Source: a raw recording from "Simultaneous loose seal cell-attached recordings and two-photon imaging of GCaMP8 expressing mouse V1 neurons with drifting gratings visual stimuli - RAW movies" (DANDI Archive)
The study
Layer 2/3 neurons of mouse primary visual cortex express a jGCaMP8 calcium sensor after AAV injection (synapsin promoter). Under light anaesthesia, somata and neuropil are imaged while a loose-seal pipette records action potentials from one neuron and full-field gratings are shown to the opposite eye.

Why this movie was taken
It is one of many recordings made to compare sensor fluorescence with spikes; it was not chosen for its content. The sensor is jGCaMP8m (brighter when calcium rises), depth about 154 µm. Top panel: fluorescence, fixed contrast. Bottom panel: dF/F of the same field against each pixel's 25th percentile in the clip, -12.3% (black) to +84.2% (white), dim pixels damped. The recorded putative pyramidal neuron is about 57% from the left and 65% from the top of each panel. Pixels 0.42 µm. Acquired at 120 Hz, 20 raw frames averaged per frame (about 0.17 s), 198 frames, 0-32.8 s, so faster changes are blurred. Smoothed; no motion or bleaching correction; possibly rotated or mirrored. Gratings (0.05 cycles/degree, 1 Hz): 90° 1.8-3.8 s, 270° 5.9-7.9, 315° 9.9-11.9, 315° 14.0-16.0, 225° 18.1-20.1, 135° 22.1-24.1, 315° 26.2-28.2, 270° 30.3-32.2.

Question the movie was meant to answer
Does fluorescence change in the recorded neuron, other cells or neuropil, and when relative to the gratings and the recorded neuron's spiking?

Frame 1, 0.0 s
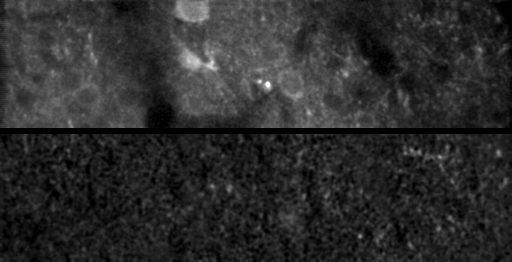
Layer 2/3 of visual cortex is resting between stimuli here, with no grating until 1.8 s, and only scattered structures sit above their own baseline. Pyramidal cells and interneurons lie in a felt of dendrites and axons. When a neuron spikes, voltage-gated channels admit calcium, which binds jGCaMP8m and brightens it; the signal then fades as calcium is pumped out and released from the sensor. Grating direction should decide which cells are driven, since many neurons here are orientation-tuned, while the pipette reports the recorded cell's actual spikes.

The recorded neuron appears as a dim ring around a darker nucleus, the usual look of healthy cells whose sensor stays in the cytoplasm. Two somata are much brighter, one with a process leaving it; that probably reflects heavy expression as much as calcium, because neither stands out in dF/F. Dark, unlabelled channels are probably blood vessels.

The recorded soma carries a faint, diffuse dF/F elevation, perhaps the remnant of earlier spiking, though one frame cannot separate this from noise or slight drift. A string of puncta in the neuropil to its upper right is also raised, suggesting calcium in boutons or dendritic segments, probably from spontaneous activity.

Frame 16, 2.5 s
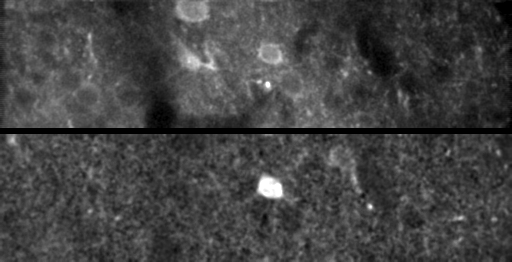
A neuron just up and left of the recorded cell is now strongly active, about 0.7 s into the 90° grating. Its soma was lost in the neuropil at 2.0 s and is now a bright ring around a darker nucleus, at or near the top of the dF/F scale. A rise this fast and large probably reflects a burst of spikes admitting calcium. Grating drive is plausible, but this is one trial; the 270° grating shares its orientation and offers a test.

The surrounding neuropil has risen slightly, consistent with wider visually driven input, and a soma to the upper right is weakly raised. That cell's neighbouring process also flashed just before the grating, as did other processes and a soma near the left edge, so spontaneous activity is mixed in.

The recorded neuron shows no response. Its ring has dimmed since the start, supporting decaying calcium from earlier spiking.

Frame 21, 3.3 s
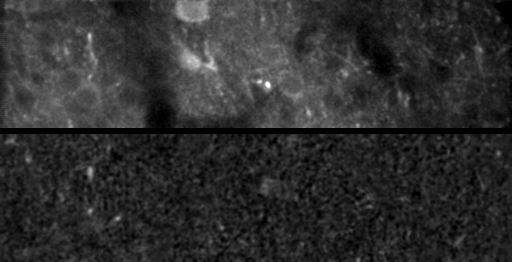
The responding neuron has stopped firing strongly and is clearing its calcium, although the 90° grating stays on until 3.8 s. Its soma loses about half its signal within 0.17 s of the peak and about three quarters within 0.33 s, then fades more slowly to a faint residue. That fits a brief burst: extrusion and buffering lower calcium quickly, jGCaMP8m releases it fast, and the tail is probably residual calcium or a few late spikes. Sustained firing would have held the soma bright. If the cell follows the 1 Hz grating cycle, it should brighten again around 3.5 s.

The weaker soma to the upper right has faded too, and the neuropil has sunk back, consistent with a shared, transient input, though slight focus drift could contribute.

Small processes now flash out of step: a branch beside the bright soma and a spot below the recorded cell near 2.8 s, then a thin vertical process on the left. These are probably local dendritic or axonal calcium events. The recorded neuron still shows no clear response.

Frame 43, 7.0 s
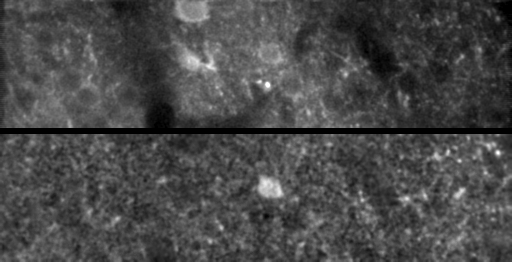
The neuron up and left of the recorded cell fires again in the 270° grating. It rises between 6.7 and 6.8 s, about 0.9 s after onset, as a ring with short dendrite stubs, and by 7.0 s has filled and begun to dim, consistent with a burst that loads the cytoplasm first. It had also brightened once more, weakly, at 3.5 s while the 90° grating was still on, one second after its first peak; that suits one burst per 1 Hz cycle, though two events cannot show it. Responding to both 90° and 270° supports visual drive and suggests orientation tuning with little direction preference, though other orientations must be seen before calling it selective.

The neuropil also follows the stimuli: raised at 2.5 s and again at 3.8-4.0 s as the first grating ended, low by 4.5 and 5.8 s, and raised from 6.2 s. Many of the same puncta toward the right edge light up at 4.0 s and during this grating, probably boutons or dendritic segments sharing visual input. Partial focus shifts could add to the diffuse rise. In the blank, a soma near the left edge and the bright spot beside the recorded cell rise at about 5.5 s, so some activity is not grating-driven.

The recorded neuron shows no rise beyond its surrounding neuropil, and the pipette registers no spikes.

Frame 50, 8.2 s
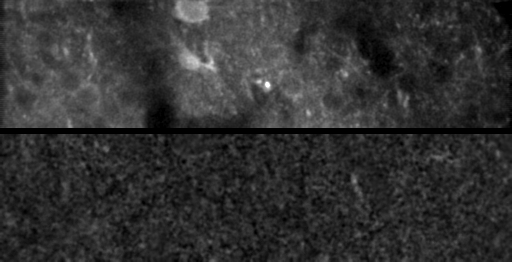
The neuropil, rather than the somata, carried most of the activity here. As the responding neuron lost most of its signal between 7.0 and 7.3 s, repeating its earlier fast clearance, the surrounding felt brightened to a peak at 7.2-7.3 s. The puncta toward the right edge rose most, probably boutons or dendritic segments summing a shared volley of input. A soma at lower left also rose, to about a third above its baseline at 7.2 s, somewhat more than the neuropil around it.

This activity had largely collapsed by 7.7 s, before the grating ended at 7.9 s, so it did not simply track stimulus presence. Adaptation, inhibition or a slow network fluctuation under anaesthesia could end it early; focus drift may add to the broad change. The strongest puncta faded later, and by 8.2 s the field was quiet. A short process at lower right flashed at 7.8 s together with the bright spot beside the recorded cell, so shared input or a small focus change competes with purely local calcium events.

The recorded soma stayed dark within the brightened neuropil and the pipette registered no spikes, so this cell did not respond to 270° on this trial.

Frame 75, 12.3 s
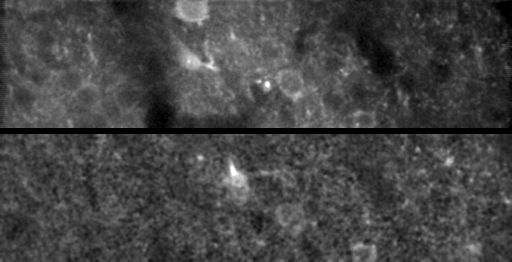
The recorded neuron fires in the first 315° grating: its soma and proximal dendrites rise by about 40% at 10.7 s, just after the pipette registers three spikes at 10.5 s, and are back near baseline by 11.0 s. The neuropil is only mildly raised then, so this is a brief somatic response about 0.6 s after onset. A lone spike at 10.0 s leaves no distinct somatic rise, probably because one spike admits too little calcium to stand out.

At 12.3 s, about 0.4 s after the grating ended, the network is active again. A tapered soma up and left of the recorded cell brightens strongly with its process; it is a separate cell from the 90°/270° responder. A soma to the lower right of the recorded cell is rising, and the neuropil is broadly raised. The recorded soma is raised too, and three spikes at 12.2-12.4 s show that this is real firing. With no grating on, this is an offset response or spontaneous activity.

Earlier, in the blank, a soma near the left edge was active from 8.5 to 10.0 s and the bright spot beside the recorded cell rose repeatedly. A soma left of the vessel and the neuropil began rising at 9.8 s, just before grating onset, so some of the activity at onset was spontaneous.

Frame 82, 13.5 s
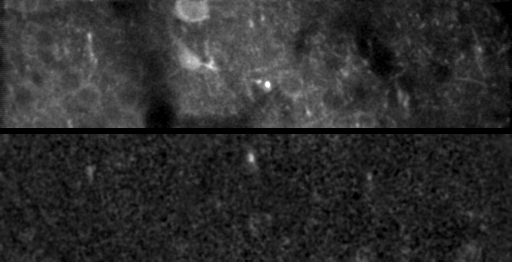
The synchronous activity after the grating ends here, and the network settles into sparse, local calcium events before the next grating at 14.0 s. The tapered soma dims by about a third at 12.5 s, with its process still visible, and drops sharply by 12.7 s, consistent with a brief burst and fast clearance.

The recorded soma stays raised at 12.5 s and falls by 12.7 s, the expected course for jGCaMP8m after the three spikes the pipette registered at 12.2-12.4 s; focus shift need not explain it. The soma to its lower right peaks at 12.5 s, at about half above its baseline, one frame after the tapered cell, so these neurons probably fired close together but not in step.

Afterwards, puncta above the recorded cell flash at different times and places, probably separate boutons or dendritic segments. A soma near the lower right corner and, more weakly, one near the left edge are raised from 13.0 to 13.3 s, then fade. With no grating on, these events look spontaneous; the recorded neuron shows no further rise and no further spikes.

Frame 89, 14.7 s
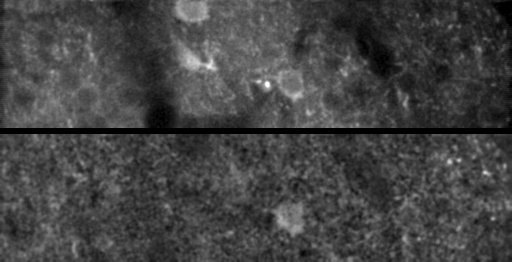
The recorded neuron fires again, about half a second into the second 315° grating. The network was at its quietest from 13.7 to 14.0 s, and at 14.3 s only a few puncta above the cell flashed while its soma stayed near baseline. By 14.5 s the soma and the stubs of its proximal dendrites are raised by about 43%, as the pipette registers five spikes at 14.4-14.6 s. Neighbouring somata do not brighten with it, as expected for this cell's own burst.

By 14.7 s the signal has dropped and become more even across the soma. Cytoplasmic calcium is probably clearing faster than calcium in the nucleus, though slight defocus could also soften the ring. Meanwhile the neuropil and right-hand puncta keep rising, so the cell fired early in a wider network response. The first 315° grating also drove this cell, about 0.6 s after onset, so two trials now agree and visual drive is the simplest account. The earlier 90°/270° responder stays silent, so the two cells appear to prefer different gratings.

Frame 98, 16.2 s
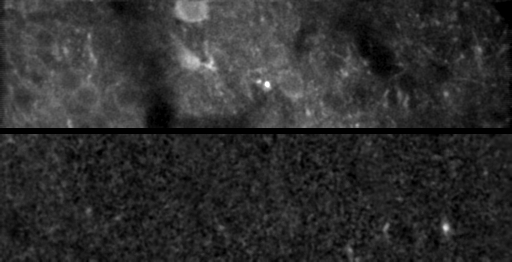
The recorded neuron does not sustain its firing. Its soma is back near the level of its neuropil by 15.0 s, with a full second of the 315° grating left, which fits a brief burst and fast calcium clearance. It then rises again, weakly, at 15.7-15.8 s, to about 20% while the neuropil around it stays near 10%; the pipette registers two spikes at 15.7 s, so this is renewed firing. It follows the first burst by 1.1-1.3 s, roughly one grating cycle, as expected if the drifting bars drive the cell at a preferred phase.

Activity lasts longer in the upper-right neuropil. A row of puncta, possibly boutons along one axon, stays raised through 15.7 s, and one spot flares at 15.2 s but is nearly gone by 15.3 s, probably a local calcium event. The neuropil then sinks to near silence by 16.2 s, having declined before the grating ended, as with 270°.

A lower-right punctum is active at 15.0 s, fading at 15.2 s, absent from 15.3 to 15.8 s, then bright at 16.0-16.2 s. The one-second interval suits the grating cycle, but a single repeat could be spontaneous or a process moving through focus.

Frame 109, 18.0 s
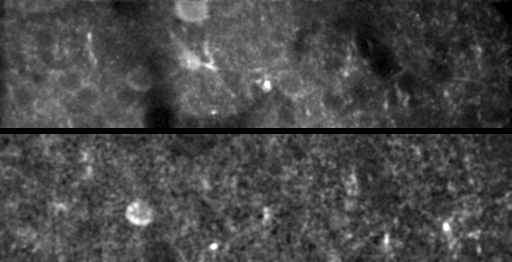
Spontaneous activity recruits different neurons in turn during this blank, before the 225° grating at 18.1 s. A soma near the left edge rises as a ring at 17.0 s, then fills and shows a process at 17.2-17.3 s, fitting a burst with cytoplasmic calcium leading the nucleus; it stays partly raised to 18.0 s. At 17.2 s a soma at the lower edge fires a stronger burst, about half above its baseline, and falls to well under half of that within 0.17 s. A soma beside the bright spot left of the recorded neuron and several short processes also rise at 17.2 s, without wider neuropil activation.

By 17.8 s a different soma, left of the vessel, begins to rise, and by 18.0 s it is strongly raised around its darker nucleus, probably from a burst of spikes. The neuropil rises broadly too, ahead of the grating, so visual onset is an unlikely cause. Fine structure across the field changes at the same moment, however, so focus shift may contribute.

The lower-right punctum, lost after 16.2 s, returns at 18.0 s without a grating, weakening the idea that it follows the grating cycle. The recorded neuron shows no distinct rise and fires no spikes.

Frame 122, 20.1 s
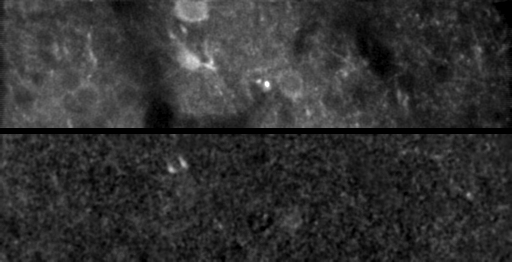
The recorded neuron fires a long burst about half a second into the 225° grating: the pipette registers ten spikes from 18.6 to 19.1 s. Its soma is near the level of the neuropil until 18.5 s, stands out as a raised ring at 18.7 s, and climbs to a peak about 80% above baseline at 19.2 s. The rim leads during the rise and the centre stays brighter during the fall, consistent with calcium reaching the cytoplasm first and clearing later from the nucleus, though out-of-focus cytoplasm may contribute. Most of the signal is gone by 19.5 s; an even residue lingers to 20.0 s, with a single spike at 19.9 s adding little.

The latency resembles the 315° responses, yet 225° is the orthogonal orientation. This suggests broad tuning or a strong influence of network state. The earlier 90°/270° responder shows no clear rise.

Right-hand puncta are rising at 18.3 s and the neuropil peaks near 19.0 s, halves by 19.3 s and is quiet only as the grating ends at 20.1 s. The soma left of the vessel fades to the neuropil level by about 18.7 s, so its burst was brief. Two short processes above the bright soma light up at 20.1 s, probably local calcium events.

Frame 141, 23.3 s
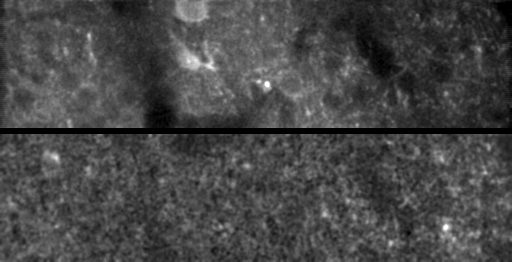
The 135° grating, from 22.1 s, coincides with a brief, modest rise in the recorded neuron within a fluctuating population response. Its soma is near baseline at 21.6 s, appears as a raised ring at 22.3 s, and is no longer distinct by 22.8 s; the pipette registers two spikes at 22.2 s. They come only about 0.1 s after onset, earlier than this cell's main 315° and 225° bursts, so spontaneous firing cannot be excluded. This grating shares its orientation with 315°, but the 225° response still argues against sharp tuning.

The neuropil rises in two separate waves: one peaks at 22.5-22.6 s and has almost gone by 23.1 s, and a second is up across the field at 23.3 s, when one lower-right punctum is especially bright. At upper left, a compact spot flares from 22.6 s, then weakens while a faint rounded body remains raised around it. This could be a small soma with calcium concentrated at one pole, or an active process crossing it.

The preceding blank holds scattered activity without neuropil recruitment. The soma to the lower right of the recorded cell bursts at 20.8 s, one of a pair of somata left of the vessel rises as a ring at 21.1 s, not the one active at 18.0 s, and a soma at the lower edge is raised at 22.1 s.

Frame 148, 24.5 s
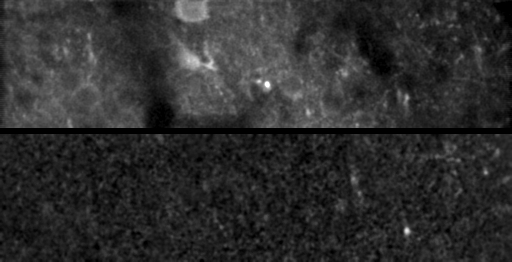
The right-hand neuropil surges again near the end of the 135° grating. The rise at 23.3 s had subsided by 23.6 s, and a further wave follows at 24.0 s, similar in size on the right and weaker on the left. Puncta and a beaded process toward the right edge stand out at 24.0-24.1 s, probably boutons sharing a volley, and are mostly quiet by 24.5 s. The waves are only about 0.7 s apart, shorter than the 1 s grating cycle, so an internal network rhythm may shape them.

The tapered soma up and left of the recorded cell begins to rise at 23.8 s, reaches about 40% at 24.0 s and is a faint round residue by 24.1 s, probably a brief burst. It is the cell that was active after the first 315° grating, so its firing is not confined to grating offset. The recorded neuron shows no distinct rise, although the pipette registers one spike at 23.9 s: a lone spike is lost here in the rising neuropil.

A process beside the right-hand vessel and another at lower right appear together at 23.6 and again at 24.5 s, each time when the neuropil is low. That pairing suggests focus shift, perhaps from breathing, rather than calcium alone.

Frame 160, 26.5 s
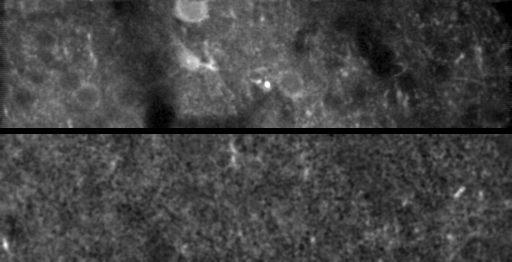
The recorded neuron fires at about 26.1 s, at or just before the onset of the 315° grating (26.2 s), too early for a visual response. Its soma, near baseline at 25.8 s, is raised almost evenly across cytoplasm and nucleus, so the spikes probably came slightly earlier. The adjacent bright spot rises too, perhaps a neighbouring process. Little of the somatic signal remains by 26.5 s, fitting a brief burst. Spontaneous firing so close to an onset makes the 135° rise at 22.3 s less secure as a visual response.

The network was almost silent at 24.8 s. At 25.5 s, widely separated spots flashed together, including the branch beside the bright soma, a process on the left and a lower-right punctum, then faded within about 0.3 s. Shared spontaneous input is possible, but coincidence or focus shift could also explain it.

By 26.5 s the neuropil is broadly raised, consistent with early grating drive, though slight focus change could contribute.

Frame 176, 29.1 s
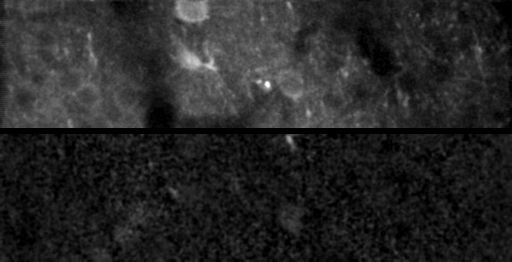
The recorded neuron fires two strong bursts during the third 315° grating: the pipette registers seven spikes at 26.5-26.9 s and eight at 27.6-27.9 s. Its soma climbs from 26.6 s to about 68% above baseline at 27.0 s, dims to about 17% by 27.5 s, then rises to its largest signal so far, close to double baseline, at 28.0 s. Cytoplasmic calcium therefore fell and was renewed by fresh spikes. The peaks are 1.0 s apart, as expected for one burst per 1 Hz cycle, although two bursts cannot establish phase locking. All three 315° trials have now driven the cell, with increasing strength.

The neuropil rises with both bursts and dips between them, suggesting shared rhythmic input, with focus change a possible contributor. A lower-left soma brightens as a ring at 27.6 s. The recorded soma keeps an even, fading residue to 29.0 s, probably slow nuclear clearance.

Other cells fire after offset at 28.2 s. The tapered soma peaks at 28.5 s, as it did after the first 315° grating, though not after the second. A soma at the lower edge peaks at 28.6 s, and two adjacent somata left of the vessel burst together at 28.8 s, each more than half above baseline. The neuropil is raised with them, so this is probably an offset or rebound response. By 29.1 s the network is almost silent.

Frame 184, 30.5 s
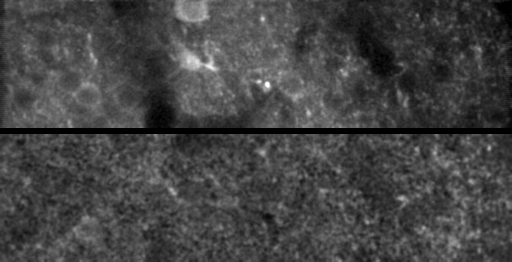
The neuropil is waking from a quiet blank, about 0.2 s after the 270° grating began at 30.3 s. It was still low at 30.3 s and is broadly raised by 30.5 s, in the felt and puncta toward the right edge as elsewhere, as expected if fresh visual input is reaching many boutons and dendrites together. A soma at lower left begins to brighten as a ring, already above its surrounding neuropil; slight focus change could sharpen its outline, but spiking is plausible.

During the blank, activity was mostly local. The branch beside the bright soma flashed at 29.6 s, weakened, then flashed again at 30.0 s, while its outline changed, so movement through focus competes with calcium. A soma at the lower edge rose as a ring at 29.8 s, perhaps a brief spontaneous burst. The neuropil flickered weakly upward at 30.1 s, before the grating.

The recorded neuron's residue had faded by 29.6 s, and it shows no response yet. Nor does the earlier 90°/270° responder, which fired 0.9 s into the first 270° trial.

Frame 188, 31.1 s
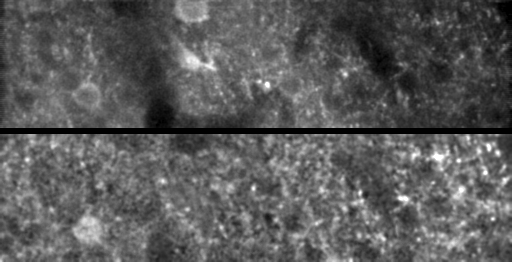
The lower-left soma fires a strong burst about half a second into the second 270° grating. Its ring, faint at 30.5 s, strengthens by 30.6 s and approaches the top of the dF/F scale at 30.8 s around a less raised nucleus. The ring then falls quickly, leaving an almost even glow across the soma by 31.1 s, which fits spike-driven calcium entering the cytoplasm first, then clearing there faster than in the nucleus. Focus shift, my earlier caution for this cell, cannot easily explain so large a rise or that sequence. If this is the soma that rose modestly in the first 270° trial, visual drive gains support, but it probably also fires spontaneously.

The neuropil keeps rising as this cell fades, with right-hand puncta brightest at 31.1 s, probably boutons and dendrites gathering shared input, though slight focus drift may add. The recorded neuron and the earlier 90°/270° responder still show no distinct rise.

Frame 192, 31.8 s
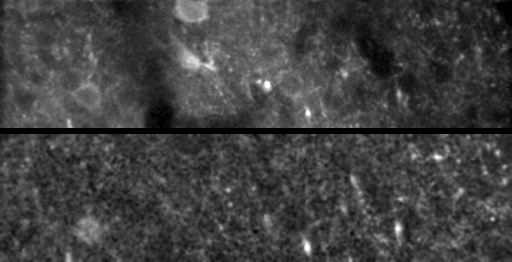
The network's response to the second 270° grating weakens before the stimulus ends at 32.2 s. The right-hand neuropil stays high to 31.5 s, then sinks by more than half to 31.8 s, though it remains well above its resting level. A beaded process near the right edge stands out as the felt fades, probably an axon or dendrite retaining calcium longer; only a few puncta remain strongly raised.

The lower-left soma keeps an even, slowly fading glow. Because it sinks together with the neuropil, some of that glow is probably surrounding signal, but it stays above it, which supports slow clearance without a second strong burst.

At 31.8 s several widely separated processes appear together: below the recorded cell, at lower right, beside the right-hand vessel and at the lower left edge. The rest of the tissue keeps its usual appearance, so a clear movement is not evident; local calcium events in separate neurites and a small axial shift both remain possible.

The recorded neuron shows no response and fires no spikes. The earlier 90°/270° responder stays silent past its previous latency of 0.9 s, leaving its tuning unconfirmed.

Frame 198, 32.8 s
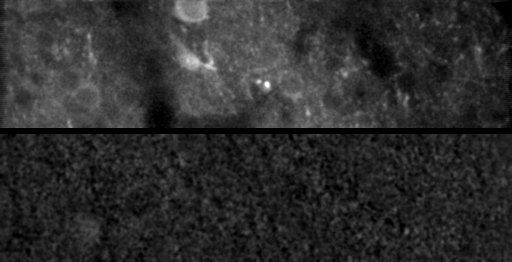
The network gives one more, weaker wave of activity around the end of the 270° grating, then returns to its resting level. The neuropil rises again across the field at 32.1-32.3 s, to about 60% of its 31.1 s peak, sinks by 32.5 s and is near baseline by 32.8 s. This wave follows the 31.1 s peak by about one grating cycle, which suits shared rhythmic input, though network fluctuation or focus change could also produce it.

The lower-left soma dips at 32.1 s, brightens almost evenly across cytoplasm and nucleus at 32.3 s, then fades to a trace. A few new spikes are possible, but nuclear calcium should not dip and recover so quickly, so focus shift probably contributes. The processes that appeared together at 31.8 s have largely faded by 32.1 s, as brief local events or a small shift would both allow.

The recorded neuron shows no distinct rise and no spikes in this second 270° trial, unlike its strong bursts during the third 315° grating.

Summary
Layer 2/3 neurons admit calcium when they spike, and jGCaMP8m brightens until the calcium is cleared. Here a restless network under light anaesthesia combined brief somatic bursts with broader neuropil waves. A neuron up and left of the recorded cell rose during the first 90° and 270° gratings (2.3-2.5, 6.8 s), but not during the second 270°. The recorded neuron rose in all three 315° gratings (10.7; 14.5 and 15.8; 27.0 and 28.0 s), strongly in the 225° grating (peak 19.2 s), modestly near 135° onset (22.3 s), and outside gratings at 12.3 and 26.1 s. A lower-left soma rose strongly during the second 270° grating (30.8 s). Somata also fired in blanks: near the left edge (for example 8.5-10.0 s), at the lower edge (17.2 s), left of the vessel (18.0 s), and in a group just after the third 315° grating (28.5-28.8 s). Neuropil usually rose with gratings but also without them, and by 32.8 s had returned to its resting level.

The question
Yes: fluorescence changes in the recorded neuron, other somata and neuropil. Every recorded event of two or more spikes was followed within about 0.2 s by a somatic rise, from about 20% for two spikes to 70-100% for seven to ten. Single spikes (10.0, 19.9, 23.9, 28.5 s) left no distinct rise; with GCaMP6, population imaging likewise misses most one- and two-spike events (PMC8060029). The spikes confirm the weaker rises at 12.3, 15.8 and 22.3 s. Firing to 315° and 225° began mainly 0.3-0.6 s after onset, the two spikes at 22.2 s came 0.1 s after 135° onset, and those at 26.0 s preceded a grating. There were no spikes to 90° or 270°. Neuropil averaged about 12% during gratings and 2% between them, often falling before offset. Shared neuropil signals that are strong and reliable under light anaesthesia are known in mouse V1 (PMC5519560). One to three trials per direction cannot establish tuning, and 0.17 s averaging hides exact latencies.

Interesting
Somatic calcium appears to move from a bright ring to an even, fading glow in the recorded neuron (18.7-19.7 s and 28.0-29.0 s) and the lower-left soma (30.8-31.1 s). Nuclear calcium may rise and clear later; a delayed nuclear rise is known in cultured hippocampal neurons (PMC9795003). I am moderately confident, because the sensor is largely kept out of the nucleus and out-of-focus cytoplasm could mimic it. Motion-corrected, full-rate cytoplasmic and nuclear traces aligned to spikes would test it.

The recorded neuron fired again about 1 s after its first burst in the second and third 315° gratings and, with one spike, in the 225° grating; neuropil peaks were also 1.0 s apart in the third 315° and second 270° gratings. This suits the 1 Hz cycle, but the 135° waves were 0.7 s apart, and lightly anaesthetised rat visual cortex oscillates at 0.5-3.5 Hz by itself (PMC7900541). Confidence is low to moderate; varying temporal frequency and measuring phase would separate these.

A tapered soma, distinct from the 90°/270° responder, rose after the first and third 315° gratings (12.3, 28.5 s), with other somata joining each time. It did not do so after the second, and it also rose during 135° (24.0 s). An offset response is possible but unreliable. Confidence is low; many randomised gratings of different durations, with a fixed cell mask, would decide.

